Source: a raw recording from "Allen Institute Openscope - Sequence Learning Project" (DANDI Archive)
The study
Head-fixed mice on a running wheel passively watch three 2 s natural movie clips (A, B, C) while two-photon microscopy images four visual cortical areas at two depths each. Random-order sessions come before and after training with the fixed sequence A-B-C. The study asks whether cortical neurons come to predict a learned sequence, and whether this is common to several areas.

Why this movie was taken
It is one excerpt of many, not chosen for what it shows. Awake male mouse 703100 (143 days; Cux2-CreERT2;Camk2a-tTA;Ai93) has three earlier training sessions on record; this is a random-order session, 41 min in. Area AM, 174 µm deep. GCaMP6f in upper-layer excitatory neurons brightens when a cell fires. Left: fluorescence. Right: dF/F against each pixel's median in this clip, black 0% to white +101%; flickering speckle is noise. It lasts 59.58 s in 161 frames (about 0.37 s apart, 4 raw frames averaged each); pixels 1.2 µm. Smoothed and motion-corrected. Clips or grey screen change every 2 s; onsets include B 0.8, grey 2.8, B 4.8, B 6.8, A 8.8, grey 10.8 and 12.8, C 18.8 s. Mean running speed is 8 to 27 cm/s per 3 s. Brief events are blurred, and constantly active cells may look dark at right.

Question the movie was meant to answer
Which cells change brightness, when, and does this bear any relation to the clips, grey screen or running?

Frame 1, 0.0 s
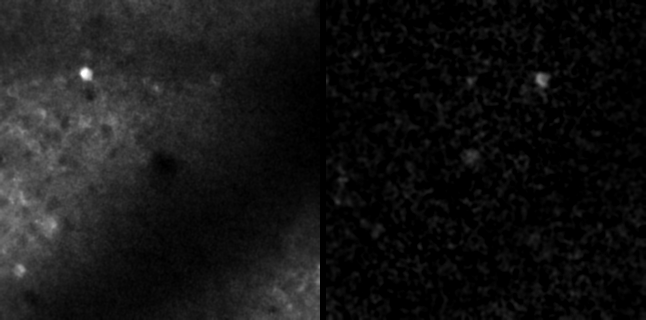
These are upper-layer excitatory neurons of area AM, a higher visual area that receives input from primary visual cortex and other regions. When such a neuron spikes, calcium enters and GCaMP6f brightens within tens to hundreds of milliseconds, then fades over roughly a second. A glow can therefore outlast the spikes that caused it. Responses in AM can depend on the image, on running and arousal, and on expectation; this session presents clips in random order, so a single response cannot establish learned prediction.

Labelled somata and neuropil fill the tissue to one side and reappear in the opposite corner. The dark oblique band between them is probably the shadow of a surface vessel, and the round dark spot at its edge perhaps a vessel in cross-section, so activity there is probably undersampled.

Activity is sparse now, with a grey screen on for the past 1.2 s. One faint, ring-like soma in the dim tissue, level with the upper margin of the bright tissue, stands about 45% above its own median, so it has probably fired recently without a clip on screen. Two weaker patches, one beside the dark round spot, are less certain. The brightest soma stays dark in dF/F: it is near its usual level, through steady activity or high baseline fluorescence. The first listed B starts at 0.8 s, so it cannot have evoked this signal.

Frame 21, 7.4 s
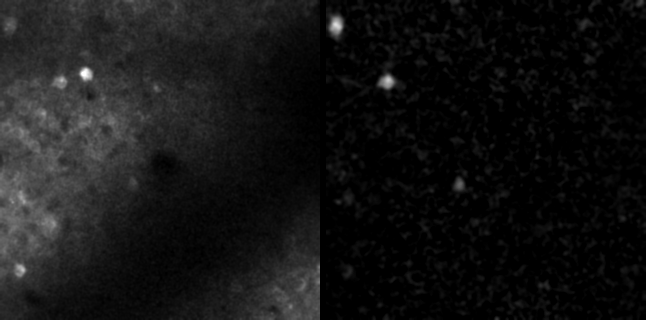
The start of B recruits several AM neurons, but one of the brightest began firing before the clip. A soma along the upper tissue margin was already brightening at 0.4 s, during grey, and peaked at 1.1 s. Others appear only at 1.1 s, 0.3 s after B onset: a soma above that margin, one in the dim tissue, smaller spots near them and a small soma by the upper border. All are near baseline by 2.6 s, as expected of short bursts followed by calcium clearance and GCaMP6f decay.

Part of the group recurs. At 5.2 s, 0.4 s into the second B, the dim-tissue soma and the small border soma are active again, which supports a visual response. Neither does so early in the third B, which follows B directly rather than grey. A far-corner soma fires later in the clip, at 2.2 s and again at 6.7 s.

Grey has its own set: at 3.4 s, 0.6 s after B ended, at least four somata are bright, including one beside the steadily bright cell and one in the upper corner. The upper-corner and steady-neighbour cells fire again at 7.1 to 7.4 s, with a weaker cell below the dark round spot, so they are not tied to one stimulus. Running stays between 18 and 26 cm/s, so a rest-to-run change is not the cause.

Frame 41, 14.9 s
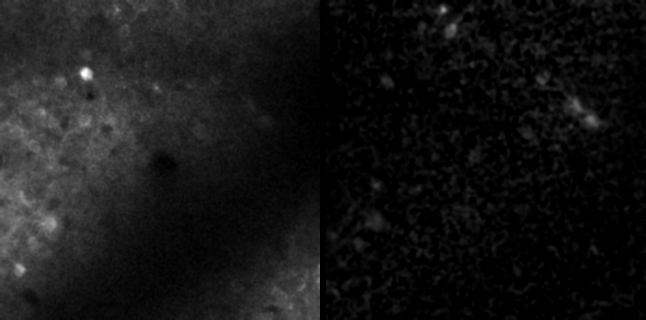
The first clip A drives a succession of AM neurons, each at its own moment. The population is nearly silent at 8.6 s. At 8.9 s, within one frame of A onset, a soma at the edge of the upper margin saturates. At 9.7 s, 0.9 s into A, four somata are bright: the dim-tissue cell seen at 0.0 s, one along the margin beside the steadily bright cell, one above that cell, and one low in the bright tissue. A cell beside the dark round spot follows at 10.1 s, then a soma high in the dim tissue and one below the dark spot at 10.8 s, as A ends. Different images within the clip could drive different cells in turn, but one presentation cannot show that.

Grey does not silence the population. A soma at the outer edge of the bright tissue and one near the dark spot fire at 11.2 to 11.5 s, 0.4 to 0.7 s into grey; both were also active 0.6 s into the earlier grey, so an offset response is plausible. In the second grey, the soma beside the steadily bright cell stays bright from 13.0 to 14.2 s, so no image is needed to drive it. Lower in the bright tissue, one soma saturates at 13.4 s and a weaker neighbour shows branching dendrites.

At 14.9 s, as B begins, the elongated signal in dim tissue is two cells, one of them the soma active in the first two Bs.

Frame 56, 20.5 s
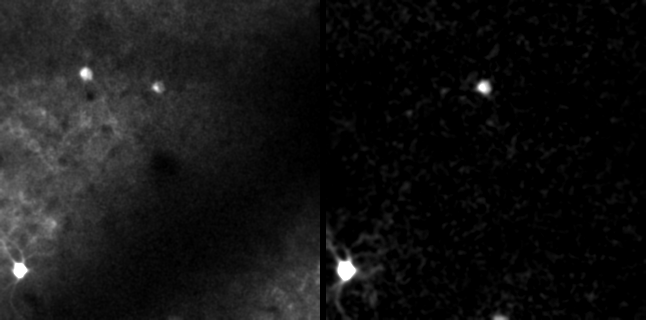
One AM neuron near the lower tissue margin has begun an intense burst, among the strongest so far. Its soma is quiet at 19.7 s and saturates at 20.1 s, 1.3 s into C, with proximal dendrites branching into the surrounding tissue. In cortical pyramidal cells, backpropagating spikes open dendritic calcium channels, so this is probably a high-rate train; a dendritic plateau potential could add to it, and the frame rate cannot separate them. The tissue-edge soma that led the response to A saturates one frame later, at 20.5 s, still during C, so it is not driven by A alone.

Earlier, the dim-tissue soma and the small border soma that answered the first two Bs respond again by 15.3 s, 0.5 s into B. Both have now fired after all three grey-to-B transitions, but not early in the two Bs that directly followed another B. Adaptation to the repeated clip, or the contrast step from grey, could explain this.

The far-corner soma is weakly active at 18.2 to 18.6 s, again late in B. Other activity is scattered: three spots in dim tissue at 16.8 s, and a soma in bright tissue at 17.9 s. A cell cut by the upper border was also bright at 17.5 to 17.9 s, about where it fired in the first B, but small tissue movements can mimic firing there.

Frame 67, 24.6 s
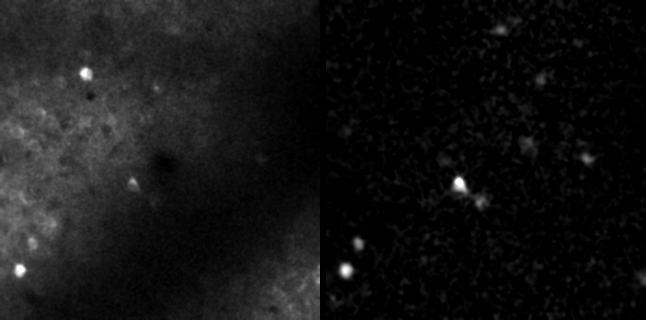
Clip A reliably drives a set of AM neurons. A has now been shown three times, and each time the dim-tissue soma, the margin soma beside the steadily bright cell and the soma above that cell brighten together: at 9.7, 21.6 and 23.5 to 23.8 s, always 0.7 to 1.0 s after onset. Cells beside and below the dark round spot come later, and a soma high in the dim tissue fires as A ends, at 22.7 s as at 10.8 s. In other recordings nearly all AM and neighbouring PM neurons fire at particular moments of a movie [PMC10619982]. Running had slowed to about 8 cm/s here, against 23 cm/s during the first A, so running does not explain the response.

The lower-margin neuron stays active far longer than one burst would explain. Its soma saturates from 20.1 to about 24.2 s and is still bright at 24.6 s, so C alone cannot account for it. Its dendrites are gone at 20.9 s, then return more strongly than before at 21.6 s, 0.8 s into A: a second volley. Slow clearance after a large calcium load may also contribute.

The soma beside the steadily bright cell saturates with dendrites at 20.9 s, within a frame of C's end, as a third, weaker soma below it also appears. Both the steady neighbour and the tissue-edge soma have faded by 22.3 s.

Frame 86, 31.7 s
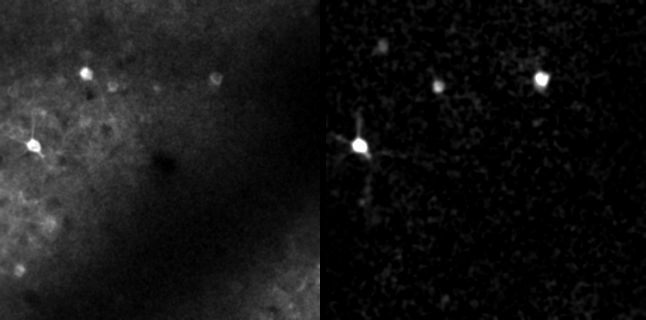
The AM response to A repeats twice more, with almost the same delay. At 25.7 s and again at 31.7 s, each 0.9 s after an A onset, the dim-tissue soma, the margin soma and the soma above the steadily bright cell are active together. That makes five of five As, including one that followed grey. Running has risen again to 20 to 22 cm/s without visibly changing the dim-tissue cell's response. Later cells also keep their place: the soma beside the dark round spot fires strongly at 26.4 s, 1.6 s into A, and those below the spot and high in the dim tissue are active by 26.8 s, as A ends. Each cell may be responding to a different image within the clip. The tissue-edge soma is the exception: it fired early in the first four As but is silent in the one at 30.8 s.

Firing during the two grey periods is sparse. The lower-margin neuron's long response ends by 27.2 s. A soma that was active 0.6 s into an earlier grey fires at 27.2 s, 0.4 s into this one. Lower in the bright tissue, a soma saturates at 29.0 s, early in the second grey, as it did in the previous second grey. The soma beside the steadily bright cell flares at 29.4 s, and a thin process without a visible soma is probably a dendrite of an out-of-plane neuron.

At 31.7 s another bright-tissue neuron saturates with dendrites visible, probably an intense burst.

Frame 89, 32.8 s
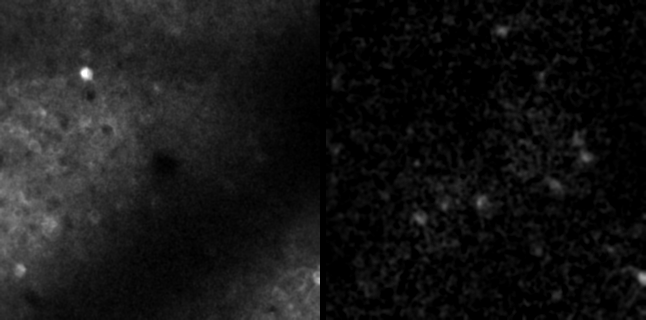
As A runs on, activity passes from its mid-clip cells to its late cells. The neuron that saturated with visible dendrites is already weak by 32.0 s, its dendrites gone, and nearly at baseline by 32.4 s. Its burst was therefore probably short and ended abruptly, unlike the lower-margin neuron's long response. The dim-tissue soma fades more gradually, leaving only a trace at 32.8 s, while a soma at the upper border brightens briefly at 32.0 s, 1.2 s into A; a weaker signal stood there at the same point of the first A.

At 32.4 s a second dim-tissue soma and, weakly, the cell beside the dark round spot are active, 1.6 s into A, close to their times in several earlier As. At 32.8 s the cell below the dark spot and the one high in the dim tissue brighten, 2.0 s after A began, as after the previous As. Those earlier As were followed by A or by grey, and this one by B, so these cells follow A's last images or its end rather than the next stimulus.

Other weak signals at 32.8 s, in dim tissue, low in the bright tissue and at the border in the opposite corner, have no such history and cannot be assigned to B, which has only just begun. The faint haze around them may be neuropil activity or slight tissue movement.

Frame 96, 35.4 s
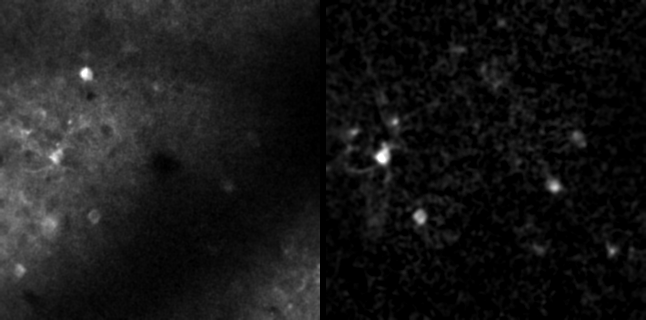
During B, activity passes quickly between small groups of AM neurons, and C then opens with an intense burst. Most of the weak set has faded by 33.5 s. At 34.3 s a soma beside the dark round spot and the far-corner soma are active. The far-corner cell is 1.5 s into B, as in most earlier Bs, so it probably prefers a late part of that clip. A cell below the first joins at 34.6 s and outlasts both at 35.0 s; it usually fires late in A, so it is not exclusive to one clip. Several cells and processes vanish by 35.0 s, and the tissue texture differs most from its usual pattern at 34.6 s, so slight axial brain movement may exaggerate the turnover.

One dim-tissue soma stays active throughout B, peaking at 34.3 s and strengthening again at 35.4 s, which suggests repeated spiking.

At 35.4 s, 0.6 s into C, a bright-tissue neuron saturates with a curved dendrite visible, probably a high-rate burst. A soma below it, weakly active at 32.8 s, is bright again. The earlier C evoked neither at this time, so C alone does not guarantee them; running is steady at about 20 cm/s, which makes a running change an unlikely trigger.

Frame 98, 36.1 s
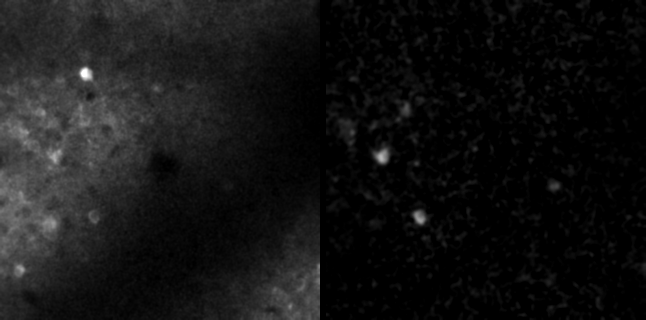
The burst is dying away while the 34.8 s stimulus is still on, so these AM neurons did not fire strongly throughout it. In the neuron that saturated, the curved dendrite is gone by 35.7 s while the soma stays bright, and the soma has clearly dimmed by 36.1 s. This order fits the end of a spike train: thin dendrites have more membrane per volume and usually clear calcium faster than somata. The surrounding haze disappears with the dendrite, so a slight focus shift may contribute.

The cells do not switch off together. The soma below it strengthens until 35.7 s, then weakens, so it probably spiked a little longer. Two small spots nearby, perhaps neighbouring cells or dendrite segments, remain at 35.7 s and largely fade by 36.1 s. Another spot above them appears only at 35.7 s and leaves a trace. The long-active dim-tissue soma fades steadily, and its fainter companions are gone. Staggered ends suggest individual firing patterns rather than one shared off signal, though decay from different peaks would look similar.

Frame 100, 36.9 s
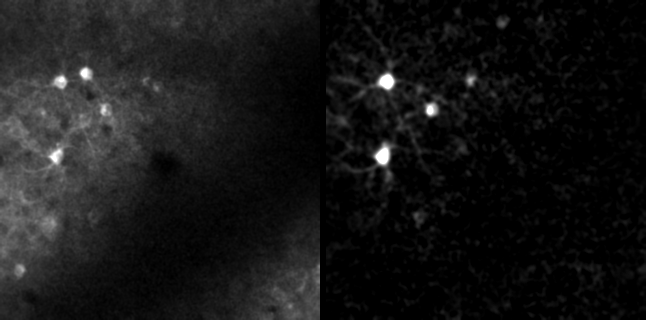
Several AM neurons fire almost together as the first of two successive Cs ends, two of them intensely. The bright-tissue neuron whose burst was dying away fires again: its soma, still fading at 36.5 s, saturates at 36.9 s with the same curved dendrite and several others visible. Beside the steadily bright cell, a soma quiet at 36.5 s also saturates, with branching dendrites. Both probably fired high-rate bursts whose spikes spread into the dendrites. A third soma nearby brightens strongly, with weaker ones beyond it and in the dim tissue.

The soma beside the steadily bright cell and the third soma also fired together at 20.9 s. Both times fall 2.1 s after a C onset, within a frame of its end; A followed the earlier C and another C follows this one. Late images in C, or its offset, could therefore drive this pair, whatever comes next. The steady neighbour has also fired in grey and in B, so it is the less selective of the two. The repeating neuron fits no such rule, since it bursts 0.6 s and then 2.1 s after the same onset. The weak cell beyond the group was already faintly active at 36.5 s.

The lower soma drops to a weak signal meanwhile. Running is steady near 21 cm/s, so a change in speed is not evident as the cause.

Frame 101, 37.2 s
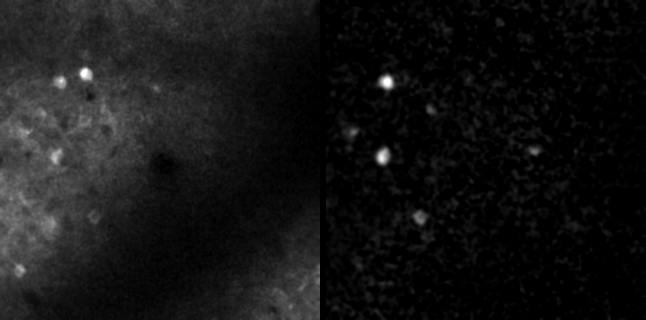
The shared burst at C's end lasted briefly. The soma beside the steadily bright cell, quiet at 36.5 s, is still strongly bright in dF/F, and the repeating neuron below it has dimmed but stays well above baseline. Both have lost every visible dendrite within one frame, consistent with spiking having slowed or stopped and thin dendrites clearing calcium first.

The third soma falls from near saturation to a trace in about 0.4 s. Other neurons here have dropped as quickly, including the one that burst at 31.7 s and the cell beside the dark round spot after 24.6 s, so a very short spike train is enough to explain it. The lower soma brightens slightly again, probably through renewed spiking. The texture of the inactive tissue shows no clear change between 36.9 s and now, so a shift in depth is not needed, though a very small one cannot be excluded.

A faint soma in bright tissue and a spot beside the dark round spot also appear, 0.4 s into the second C. The bright-tissue soma was also active at 35.4 to 35.7 s, 0.6 to 0.9 s into the first C, so C may drive it, but two presentations are few.

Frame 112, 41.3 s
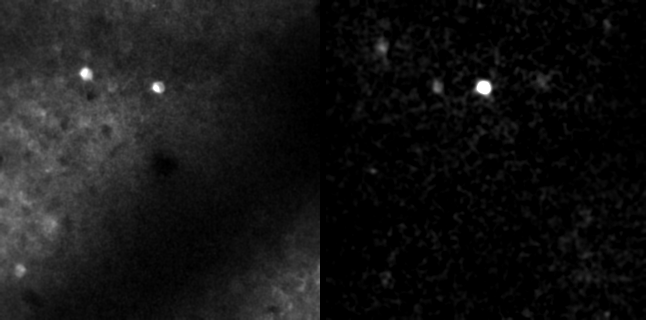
The ensemble breaks up through C and B, and A then starts its own set again. A bright-tissue soma peaks at 37.6 s, 0.8 s into the second C, close to its timing in the first. The repeating neuron fades slowly and is still weakly bright at 38.7 to 39.1 s, so it probably spiked longer than the soma beside the steadily bright cell, which is faint by 38.0 s. The lower soma stays bright until 38.0 s, and a soma in the opposite corner takes a brief turn then.

As the second C ends, the same two cells return: the third soma of the earlier burst at 38.7 s and the soma beside the steadily bright cell, strongly, at 39.1 s, 1.9 and 2.3 s after C onset. That is the third C with this pair near its end, out of three. A and C followed the first two and B follows this one, so the response belongs to C's last images or its offset rather than to the next clip.

B then passes almost silently until its far-corner soma fires at 40.2 to 40.6 s, again 1.4 to 1.8 s after onset. At 41.0 to 41.3 s, 0.2 to 0.5 s into A, the tissue-edge soma saturates, without obvious dendrites, and the mid-clip A cells are beginning to brighten.

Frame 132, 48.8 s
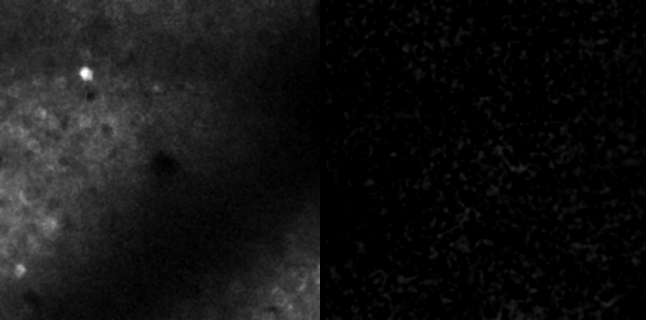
The AM population answers A with its usual succession, then falls to near silence. At 41.7 s, 0.9 s into A, the dim-tissue soma, the margin soma, the soma above the steadily bright cell and the lower soma are all bright beside the fading tissue-edge cell. The first three have now responded to six of six As. The soma beside the dark round spot follows at 42.5 s, 1.7 s into A, and the cells that mark A's end are active at 42.8 s.

B brings little: an upper-margin soma with a weak dim-tissue one at 43.2 s, and the far-corner soma faintly at 43.9 to 44.3 s. At 45.1 s, 0.3 s into C, an upper-margin soma and a weaker lower one brighten together. At C's end the third soma of the earlier bursts is weakly active, at 46.9 s, but its partner beside the steadily bright cell is silent. Two cells that fired early in previous greys are weakly active at 47.3 s; one of them, near the dark spot, is the last clear signal at 47.7 s.

The silence that follows falls in the second half of a grey screen, so absent visual drive is one likely reason. Running averages 27 cm/s, the fastest of the minute so far, so slow running cannot explain it. In other recordings faster running often goes with lower activity in AM [PMC8967903], which could contribute. The steadily bright cells keep their appearance, so lost focus is unlikely.

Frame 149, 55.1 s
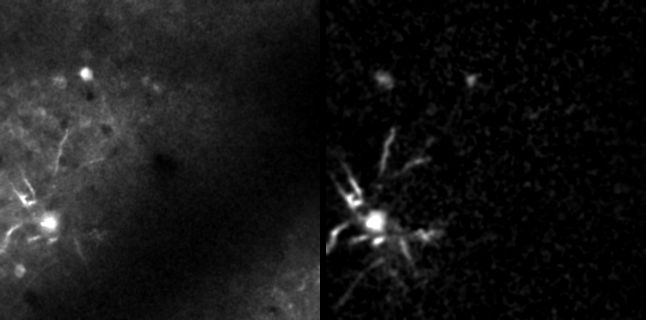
The near silence ends as soon as B replaces grey. At 49.2 s, 0.4 s after onset, the dim-tissue B soma, the small border soma and a soma above the upper margin are active. The first two have now answered all four grey-to-B transitions and, at most weakly, the Bs that followed another clip, which suggests adaptation or sensitivity to the step from grey.

Two Cs follow. An upper-margin soma with faint processes fires at 51.0 s, 0.2 s into C, as it did 0.3 s into the previous C. The lower-margin neuron brightens at 52.5 s, 1.7 s into C, far more weakly than at 20.1 s. The soma beside the steadily bright cell fires at 52.9 s, 2.1 s after C began, as in most earlier Cs. A lower bright-tissue soma saturates at 54.0 s, and the C-end soma is active again at 54.7 s.

At 54.7 s a neuron just above that lower soma is already rising with a faint arbor, around the change from C to B. At 55.1 s it saturates with dendrites radiating in many directions. The same arbor was visible at 13.0 to 13.4 s in grey, so one image does not own this response. Backpropagating spikes from a high-rate train, perhaps with dendritic plateau potentials, probably load the arbor with calcium, though some branches may belong to a neighbour.

Running stays fast, at 23 to 27 cm/s, while activity returns, so speed alone did not impose the silence.

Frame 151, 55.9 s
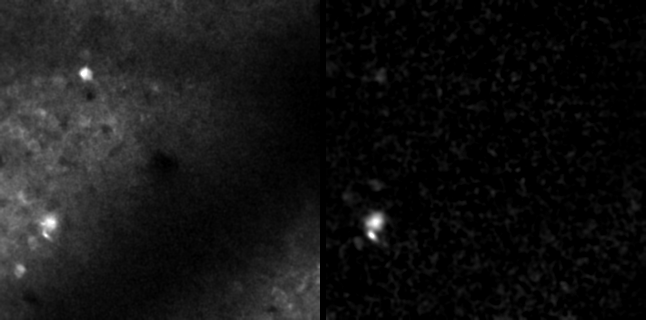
The intense burst is ending while B is still on, so the neuron's strongest firing does not last through the clip. Its soma still saturates at 55.5 s and is only modestly dimmer at 55.9 s, but its radiating dendrites are mere traces at 55.5 s and then nearly gone. As in earlier bursts, this fits slowing spikes and faster calcium clearance from thin branches. The persistent soma confirms real firing, which began by 54.7 s, around the end of C, so B cannot safely be credited with it.

One small spot breaks the pattern: bright beneath the soma at 55.1 s, absent at 55.5 s, then bright again at 55.9 s, closer to the soma and to its other side. This may be a dendrite crossing the focal plane at another depth, or a briefly active neighbouring process. The inactive tissue shows no clear texture change over these frames, so a depth shift is not needed to explain the arbor's loss, although a small one could affect this spot.

The signal beside the steadily bright cell is brightest at 55.5 s and leaves only a trace at 55.9 s. By then it lies about 8 µm from the soma that fired at 52.9 s, so it is probably a neighbouring cell giving a separate, short response. The rest of the population is almost silent.

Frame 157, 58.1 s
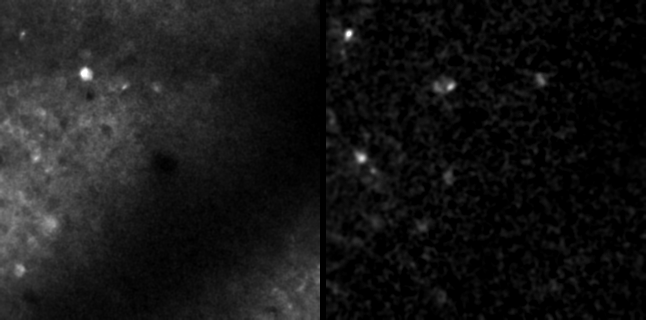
Clip A again recruits its AM neurons in their usual order while the last strong burst dies away. That neuron's soma dims steadily to a trace by 57.7 s, with no renewed rise, so its spiking has probably stopped and calcium is clearing. The spot beneath it is nearly gone by 56.2 s.

A began at 56.8 s. The tissue-edge soma appears at 57.0 s, 0.2 s after onset, with a weaker cell in the opposite corner. At 57.3 s it is fading as the margin soma and the dim-tissue soma rise; both are very bright at 57.7 s, 0.9 s into A, with a weak soma above the steadily bright cell. This is the seventh A, and the margin and dim-tissue cells have answered every one at that delay. Cells tuned to successive images in the clip explain this order best. Running is near 25 cm/s, against 8 cm/s in the As at 20.8 and 22.8 s, so the order does not depend on running speed.

By 58.1 s they weaken, while a small structure beside the margin soma, perhaps another cell or dendrite, brightens along with a bright-tissue soma and a sharp spot in the upper corner near it. Background texture is more visible in dF/F at 58.1 s, which may be neuropil activity or slight movement and makes the smallest new spots less secure.

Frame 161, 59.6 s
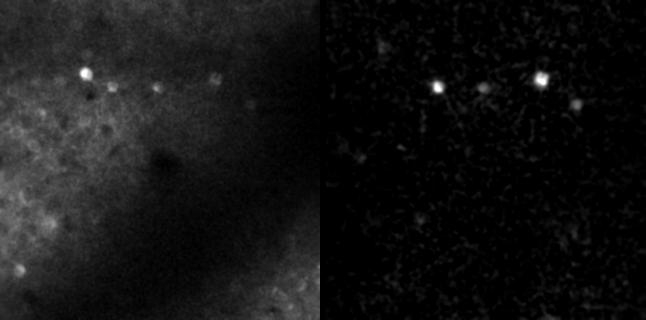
A is shown again, and its AM neurons repeat their parts a last time. The first A finishes as usual: the soma beside the dark round spot responds briefly at 58.5 s, 1.7 s in, and the cell high in the dim tissue at 58.8 s, as that A ends. The next A starts at 58.8 s. At 59.2 s the tissue-edge soma is very bright, 0.4 s in, together with a deeper dim-tissue soma usually active early in B; the edge soma was already faintly active at 58.8 s. By 59.6 s both have dimmed, as after short spike trains, and the margin and dim-tissue somata that were bright at 57.7 s saturate again, 0.8 s into A.

Those two have now peaked 0.7 to 1.0 s after the onset of all eight As, at running speeds from 8 to 25 cm/s and after grey, B, C or A. A repeated visual drive within the clip explains this far better than running or a spontaneous ensemble.

Over the minute, firing was sparse and in brief bursts, but much of it was ordered by the stimulus: A cells in succession, a late-B cell, cells for grey-to-B steps and cells at C's end. Other neurons burst without a repeated relation to the clips. Order was random here, so these responses do not show learned prediction.

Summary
Upper-layer AM neurons combine visual, internal and behavioural input. Spiking admits calcium, and GCaMP6f reports it with a decay that outlasts the spikes. Over this minute firing was sparse and mostly in brief bursts, but a good part of it followed the clips. Each A drove cells in turn: a tissue-edge soma within 0.5 s, a margin soma, a dim-tissue soma and one above the steadily bright cell at 0.7 to 1.0 s, a cell beside the dark round spot at 1.5 to 1.8 s, and two more as A ended. A far-corner soma fired late in B, two cells answered B after grey, and one or two fired around C's end. Other bursts had no repeated relation to the clips: the lower-margin neuron stayed bright from 20.1 s past 24.6 s with two dendritic volleys, and neurons with visible dendrites burst at 31.7, 35.4, 36.9 and 55.1 s. The population was almost silent at 48.0 to 48.8 s, in grey.

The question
Largely yes for clips. The margin and dim-tissue cells responded to all eight As (9.7, 21.6, 23.5 to 23.8, 25.7, 31.7, 41.7, 57.7, 59.6 s) and to no other clip at that delay. Of 56 active spots, 14 depended on the stimulus at p<0.01 when labels were shuffled; about one is expected by chance. Grey also recruits cells, some shortly after a clip ends. Running never stopped. A responses were present at 8 and at 25 cm/s, so running does not cause them. Population activity was lower at faster speeds (rank correlation about -0.5 over twenty 3 s means), in line with other AM recordings [PMC8967903], but one minute with unbalanced stimuli is weak evidence. Learned prediction is not shown. In a recording of what appears to be the same field ten days earlier, before training, the soma above the steadily bright cell already responded to all five As at 0.7 to 0.9 s, so at least that response did not need training.

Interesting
1. *A succession of cells through A.* The order repeated across presentations. Successive images probably drive different cells; nearly all AM and PM neurons elsewhere fire at particular movie moments [PMC10619982]. Confidence is high for the timing, moderate for the cause. Playing A reversed, or cut into shuffled segments, would test whether the order follows the images.

2. *B cells that need grey first.* A dim-tissue and a small border soma fired in all four grey-to-B transitions, but after another clip one was weak once and the other silent. Adaptation or the contrast step could explain it. Confidence is moderate, with few events. Presenting B after A, B, C and grey equally often, and A or C after grey, would separate these.

3. *Dendrites visible with the strongest bursts.* Arbors appeared at 13.4, 20.1, 21.6, 36.9 and 55.1 s and mostly faded before the somata, suggesting spikes invading dendrites, possibly with plateau potentials. No clear depth shift was seen at 36.9 or 55.1 s, but a small one is not excluded. Fast multi-plane imaging with an activity-independent structural marker would test it.

